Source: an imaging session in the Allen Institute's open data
# A piece of visual cortex that answers a small patch better than a full screen

A screen full of moving, high-contrast stripes ought to excite the visual cortex. While this mouse rested, it barely did: the excitatory cells some 280 µm below the surface were, as a group, no more active during the stripes than during plain grey, and the tissue around them dimmed. The same stripes confined to a small patch drove three times as many cells strongly.

When the mouse ran, the advantage of the small patch shrank, as published work would predict. But the running mouse also moved her eyes, and a shift of a few degrees exaggerated that change in the cells that liked the patch. Gaze also governed how faithfully the cells repeated their response to a film. Three things therefore shaped which cells fired to a given pattern: what surrounded it, whether the animal was running, and exactly where the eye pointed.

## The circuit and the experiment

Each neuron in the primary visual cortex responds to a small region of the visual field, its receptive field. Patterns outside that region usually weaken the response, an effect called surround suppression. The cells studied here lay 242 to 322 µm deep, probably in the lower part of layer 2/3 and approaching layer 4, where input from the thalamus mainly arrives. Cells at this level combine that input with signals from their neighbours and pass the result to other cortical areas.

The mouse was a four-month-old female from the Allen Institute's V1 Deep Dive project. Her excitatory neurons made GCaMP6s, a protein that brightens after a cell fires. A two-photon microscope followed six planes, 16 µm apart and about 400 µm wide, six times a second for an hour. Many neurons showed in more than one plane, and the 2,125 outlines came down to an estimated 1,483 distinct cells.

The mouse had no task. She saw drifting stripes (gratings) in twelve directions and two stripe widths, for two seconds each, either across the full screen or, in separate blocks, in a patch about 30° wide placed over the cells' receptive fields. She also saw flashed spots, photographs, five minutes of grey, and a two-minute film shown eight times over. She ran for 47% of the session, typically at 25 cm/s, and once rested for 14 minutes. Pupil size was lost for 99% of the recording, so arousal can only be inferred. Eye position was available 37% of the time, mostly during running.

Below, a cell counts as "strongly active" when its activity over two seconds exceeds its usual level by four times its background fluctuation. This probably captures bursts and misses single spikes. Only about 2% of cells met that mark at any time, though nearly every cell met it at some point.

## A full screen of stripes fails to rouse the resting circuit

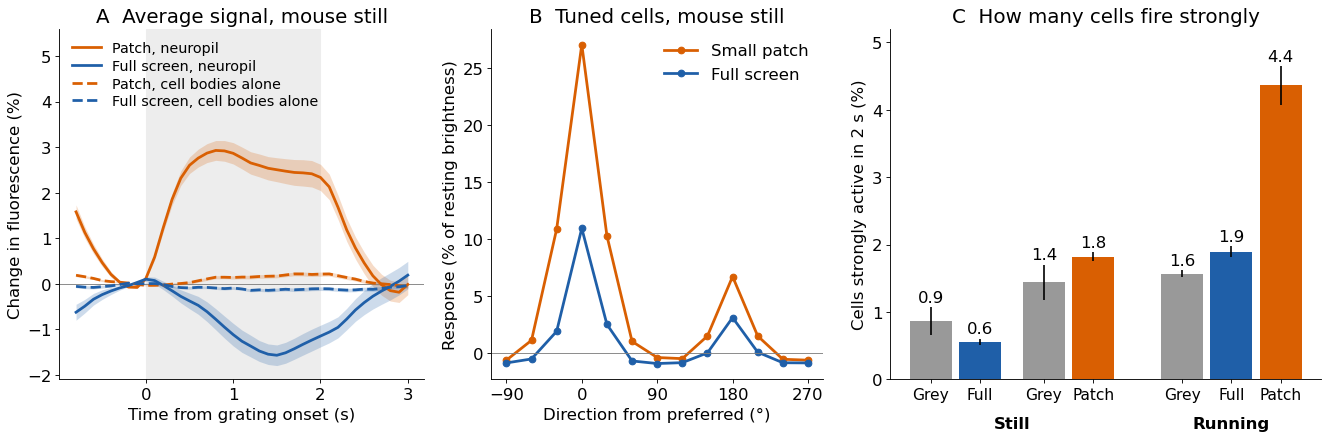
With the mouse still, the two sizes of grating pushed the tissue in opposite directions (panel A). The patch raised mean fluorescence above that of the preceding grey interval on 80% of 152 trials, although some of this was probably a rebound from the previous patch, since blank grey trials among the patches also showed a rise. The full screen lowered it on 76% of 104 trials. The decline began within half a second, reached its low point at about 1.5 seconds, and reversed when the stripes vanished.

Most of that signal came from the neuropil, the mesh of axons and dendrites around the cell bodies. It dimmed by about 1.5%, through reduced activity or perhaps partly through a change in blood flow. With its light fully discounted, the cell bodies dimmed by only 0.1%, and their brief bursts continued at the same rate as in the preceding grey. The full screen thus added nothing to the population's output, and lowered it slightly at most.

The contrast between the two sizes was firm. The patch made 1.8% of cells strongly active and the full screen only 0.6% (panel C), a gap that held however strongly the neuropil was discounted. The full-screen count was similarly low at the start of the session and about 45 minutes later. Blank trials gave 1.4% among the patches and 0.9% among the full screens, but seven of each were too few to separate either grating reliably from its own grey. Cell by cell, 29% were significantly more active with the patch and 1.3% with the full screen, or 18% and 5% with the neuropil fully discounted.

The likely cause is inhibition that grows with stimulus size. Other work has shown that somatostatin-expressing interneurons respond well to large stimuli and contribute to surround suppression (Adesnik and colleagues, 2012). No interneurons were recorded here. If they are responsible, their influence in this resting animal was enough to cancel the added excitation across the population.

## The surround trims responses but keeps their meaning

Some 49% of cells distinguished among the gratings in the patch, and 30% did so on the full screen. Those shares include running trials. At rest, with equal numbers of trials, they were about 36% and 10%.

In a group of 482 patch-tuned cells, whose preferences were established on separate trials, the best grating gave a response of 26% of resting brightness in the patch and 11% on the full screen (panel B above). The surround thus removed more than half of the response. Even cells picked for their full-screen tuning responded more to the patch while the mouse was still.

The surround also narrowed the tuning. In the patch, a direction 30° from the preferred one still gave 39% of the peak response. On the full screen it gave 24%, measured from a floor slightly below the cells' usual level.

What each cell stood for barely changed. Among the 340 cells tuned at both sizes, preferred orientation differed by a median of 9°. Activity patterns learned from the patch alone identified 85% of full-screen gratings, where chance is 4%.

This is what broad inhibition would do to selective excitation: weak responses sink below threshold and only the peak remains. A large grating also specifies its orientation more precisely than a patch holding one or two stripes, so some of the narrowing may come from the stimulus itself.

## Running roughly triples the number of cells that answer

Running raised the share of strongly active cells from 0.6% to 1.9% for full-screen gratings and from 1.8% to 4.4% for the patch. It rose from 0.8% to 2.6% for flashed spots, from 0.7% to 2.6% for a repeating set of twelve photographs, and from 1.5% to 3.3% for the film. These rises did not depend on the neuropil, but the share of cells affected did: 55% were reliably more active during running and 2% less active, or 27% and 12% with its light fully discounted.

On a grey screen the rise was smaller, from 1.2% to 1.6%, although the mouse paused there for only about 30 seconds in all. The grey screen also gives a telling comparison. Even in the running mouse, a full screen of stripes made only slightly more cells strongly active than grey did, 1.9% against 1.6%. The stripes determined which cells fired while changing their number little.

Running therefore seems mainly to amplify visual drive. This agrees with reports that its effect on excitatory cells is clear during visual stimulation and largely absent in darkness (Pakan and colleagues, 2016). Acetylcholine-releasing axons in the cortex stay active throughout locomotion (Reimer and colleagues, 2016) and are a plausible source of the gain. This session cannot separate the movement from the arousal that accompanies it. Sudden eye movements were not the main source, because the rise remained when the moments around detected ones were left out.

## Running seems to loosen the surround, and gaze exaggerates the change

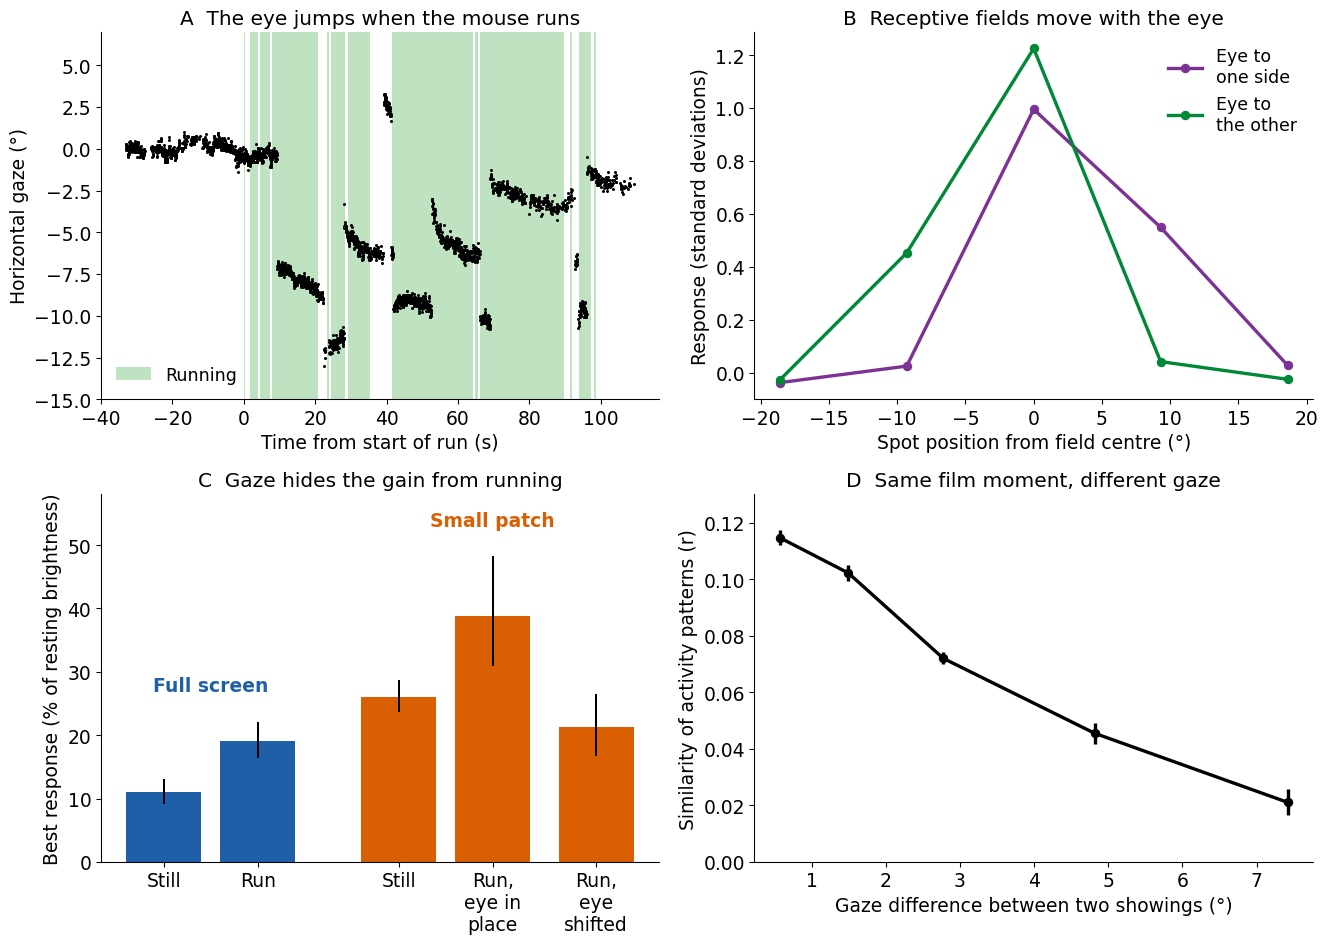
The resting eye seldom jumped, though it could drift by several degrees over minutes. The running eye made about seven detected jumps a minute, with a typical size of 6°, and it often stayed displaced for many seconds (panel A). The cells' receptive fields moved with it. Between the two outer thirds of eye positions, they slid about 6° horizontally across the screen and did not move vertically (panel B). That slide provides the approximate scale for all gaze angles given here.

This matters for surround suppression. Taken at face value, running multiplied the patch-tuned cells' best full-screen response by 1.7 and left their patch response unchanged. The full-screen response climbed from 43% to 72% of the patch response.

But the patch stayed fixed on the screen while the eye moved. On the ten running trials with the eye within about 3.5° of its resting position, the patch response grew 1.5-fold (panel C). On the twenty trials with the eye further off, typically by 8°, it fell to 0.8 of its resting size. The greater the displacement, the weaker the response (rank correlation −0.65). Full-screen responses showed no such dependence, as expected of a pattern that covers the receptive field wherever the eye points.

The displaced patch did not leave the circuit silent. It made 4.7% of cells strongly active, against 3.7% with the eye in place. Activity fell at one end of the imaged cortex and rose at the other, as expected if the patch had slid off some receptive fields and onto others.

Gaze did not explain the whole change. In the patch-tuned cells, the full-screen response with the eye in place was 49% of the patch response (95% interval 37 to 65%), close to the value at rest. But it was 59% without the unusually strong first three trials of the run. In cells chosen for their tuning at both sizes together, it rose from under 40% at rest to 64% with the eye in place. And across the whole population, the full screen made a third as many cells strongly active as the patch at rest, but half as many during running with the eye in place.

Running therefore probably did weaken the surround, as Ayaz and colleagues (2013) found in experiments that ruled out eye movements. The size of the release is uncertain here, because all thirty running trials with the patch came from one episode of about 100 seconds.

## The response to a film depends on where the eye points

The film covered the screen, yet the cells' response to it was also sensitive to gaze. One second of population activity identified which of the film's 120 seconds was playing on 70% of occasions, judged against the other showings. Chance is below 1%. During running, the figure was 86% when the eye was within 2° of its usual position, 70% at 2 to 4°, and 43% on the few occasions beyond that.

Two showings of the same moment gave activity patterns that correlated at 0.115 when gaze matched to within 1° (panel D above). The value is low partly because single cells are noisy over one second. It fell to 0.046 at a gaze difference of 4 to 6° and to 0.021 beyond 6°, while unrelated moments gave zero. About 4° was enough to halve the resemblance.

Elapsed time mattered far less. With gaze matched, showings a few minutes apart correlated at 0.118, and showings more than twenty minutes apart at 0.112.

The probable reason is that these cells respond to particular edges at particular places on the retina. A small displacement puts different detail in each receptive field, and a different sparse set of cells responds. Part of what looks like unreliability in this circuit is therefore probably a faithful response to a changed retinal image.

## At rest the code mostly survives, with one striking lapse

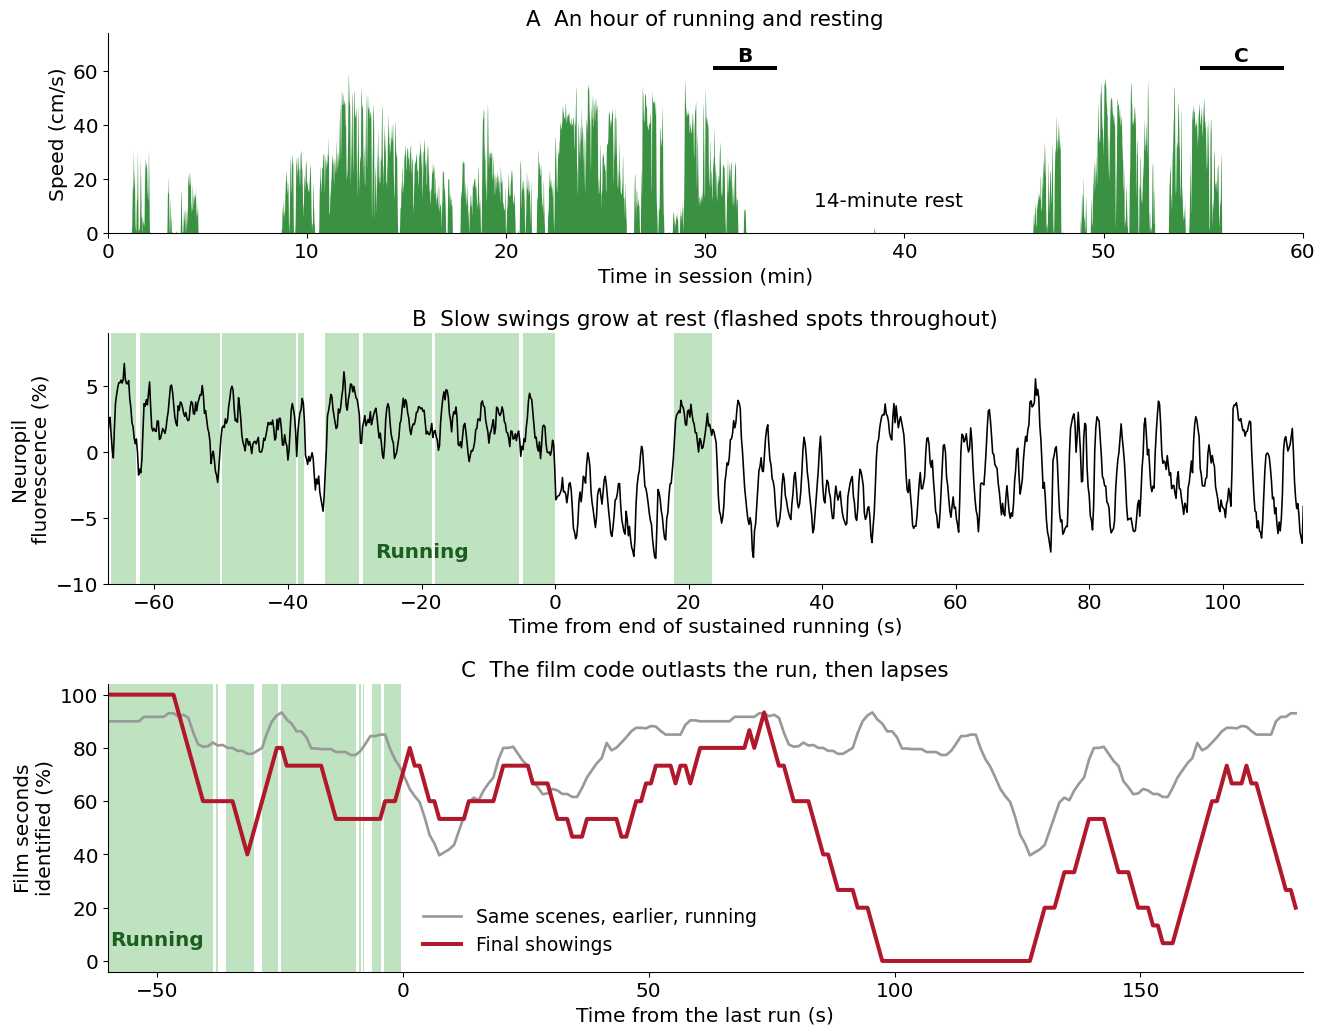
The mouse began her long rest partway through the flashed spots, so the stimulus stayed the same while her state changed (panels A and B). The neuropil dimmed, and its swings up and down every few seconds nearly doubled in size, from 1.1% to 1.9% of its brightness. They resemble the synchronised activity known from quiet wakefulness. Cell bodies shared in them only faintly: the average correlation between two cells rose from 0.003 to 0.008, and even that rise nearly vanished when neuropil light was discounted more heavily. The swings may mostly reflect input that seldom drives these cells to a burst.

Long stillness did not in itself degrade the code. Eight to thirteen minutes into the rest, the cells identified the grating in the patch on 98% of trials.

The last minutes of the session went differently (panel C). For 90 seconds after the final run, the cells kept following the film, identifying 66% of its seconds against 75% for the same scenes during running. Then, for about 45 seconds, they got few or none right, on scenes they identified 73% of the time during running. No other stretch was as poor. Afterwards they partly recovered, to 45%, with the mouse still motionless.

The cells had not gone quiet. During the lapse 1.7% were strongly active, up from 1.1% just before. Only a faint trace of the film remained in their activity. The slow neuropil swings grew by nearly half, though they stayed large during the recovery. The pattern of resting brightness across cells held steady, which argues against a slip of focus.

Gaze probably contributed, since the reflection on the cornea suggests that the eye had drifted by about 4°. But it was at least as far off during the recovery, which involved different scenes. One guess is that the mouse grew drowsy, and internally generated activity briefly outweighed the input from the eye. A drooping eyelid could have had a similar effect. This was a single episode, without a pupil measurement to decide the matter.

## Information is spread thinly over intermingled cells

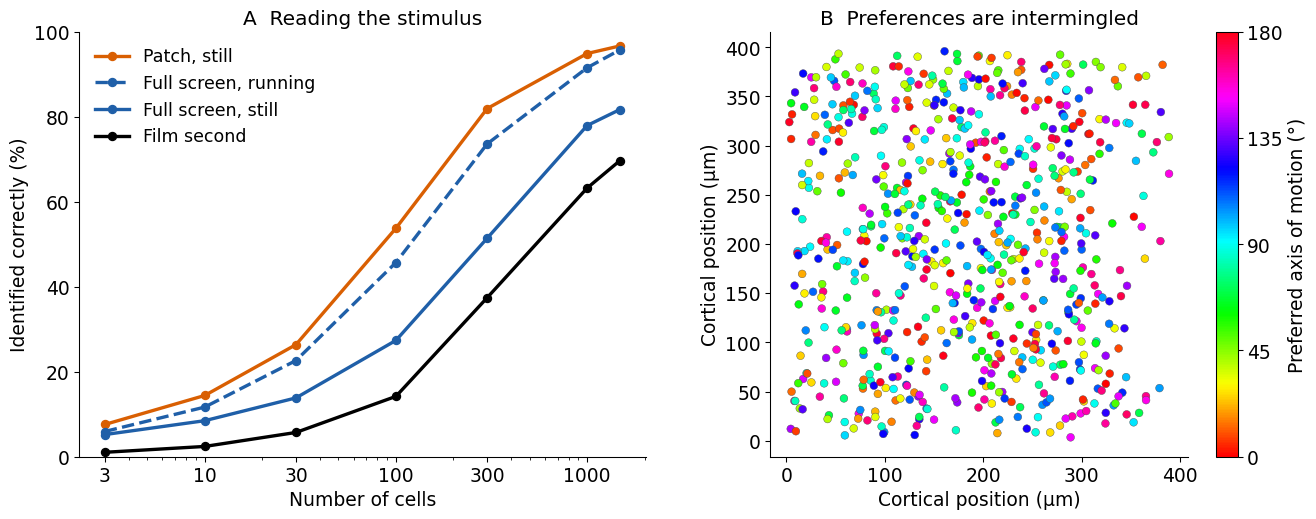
Because so few cells respond strongly at once, reading the stimulus takes many of them (panel A). With the mouse still, 30 randomly chosen cells identified which of the 24 patch gratings was showing on 26% of trials. A hundred cells reached 54%, 300 reached 82%, and the whole population 97%.

Suppression had a cost. For full-screen gratings at rest, 300 cells reached only 51%, so about three times as many cells were needed to match the patch. The narrower tuning did not make up for the weaker responses. Running recovered most of the loss, lifting 300 cells to 74%. For the film, a harder choice among 120 alternatives, 300 cells identified about 40% of the seconds.

Running itself was legible in the same population. A hundred cells told running from rest with 77% accuracy and all cells with 88%, where chance is 50%, even during a kind of stimulus not used to learn the distinction. The population's mean activity alone gave 75%.

The cells carrying these signals were arranged by position in the visual field and by little else. Flashed spots revealed receptive fields in 15% of cells. Their centres moved about 4.5° horizontally for each 100 µm of cortex, with about 8° of scatter around that trend.

Orientation preferences were almost perfectly mixed (panel B). Cells 15 to 50 µm apart differed by 44.6° on average and cells more than 200 µm apart by 45.1°, where a random arrangement gives 45°. That half degree could be chance, and neighbours were no more alike than distant cells in their responses to the film. Weak local clustering has been reported in mouse visual cortex (Ringach and colleagues, 2016), and here it was very slight at most. Inputs to neighbouring cells are probably selected cell by cell, so that any small region holds a nearly complete set of orientations.

Depth made a modest difference over these 80 µm. Patch tuning was about equally common in the upper and lower halves, at 51% and 47% of cells, while full-screen tuning fell from 35% to 25%. That hints at stronger suppression deeper down, but the balance between each cell's best patch and full-screen responses showed no trend with depth.

## What this session supports

In this one mouse, the firmest results are that a small grating drove the cells far better than a large one, that running multiplied the number of responding cells, and that a few degrees of gaze changed which cells responded. The fall below the grey-screen level is clear only in the neuropil, and the release from suppression during running rests on few trials. The roles of somatostatin interneurons and acetylcholine are taken from other work, and drowsiness as the cause of the lapse is a guess.

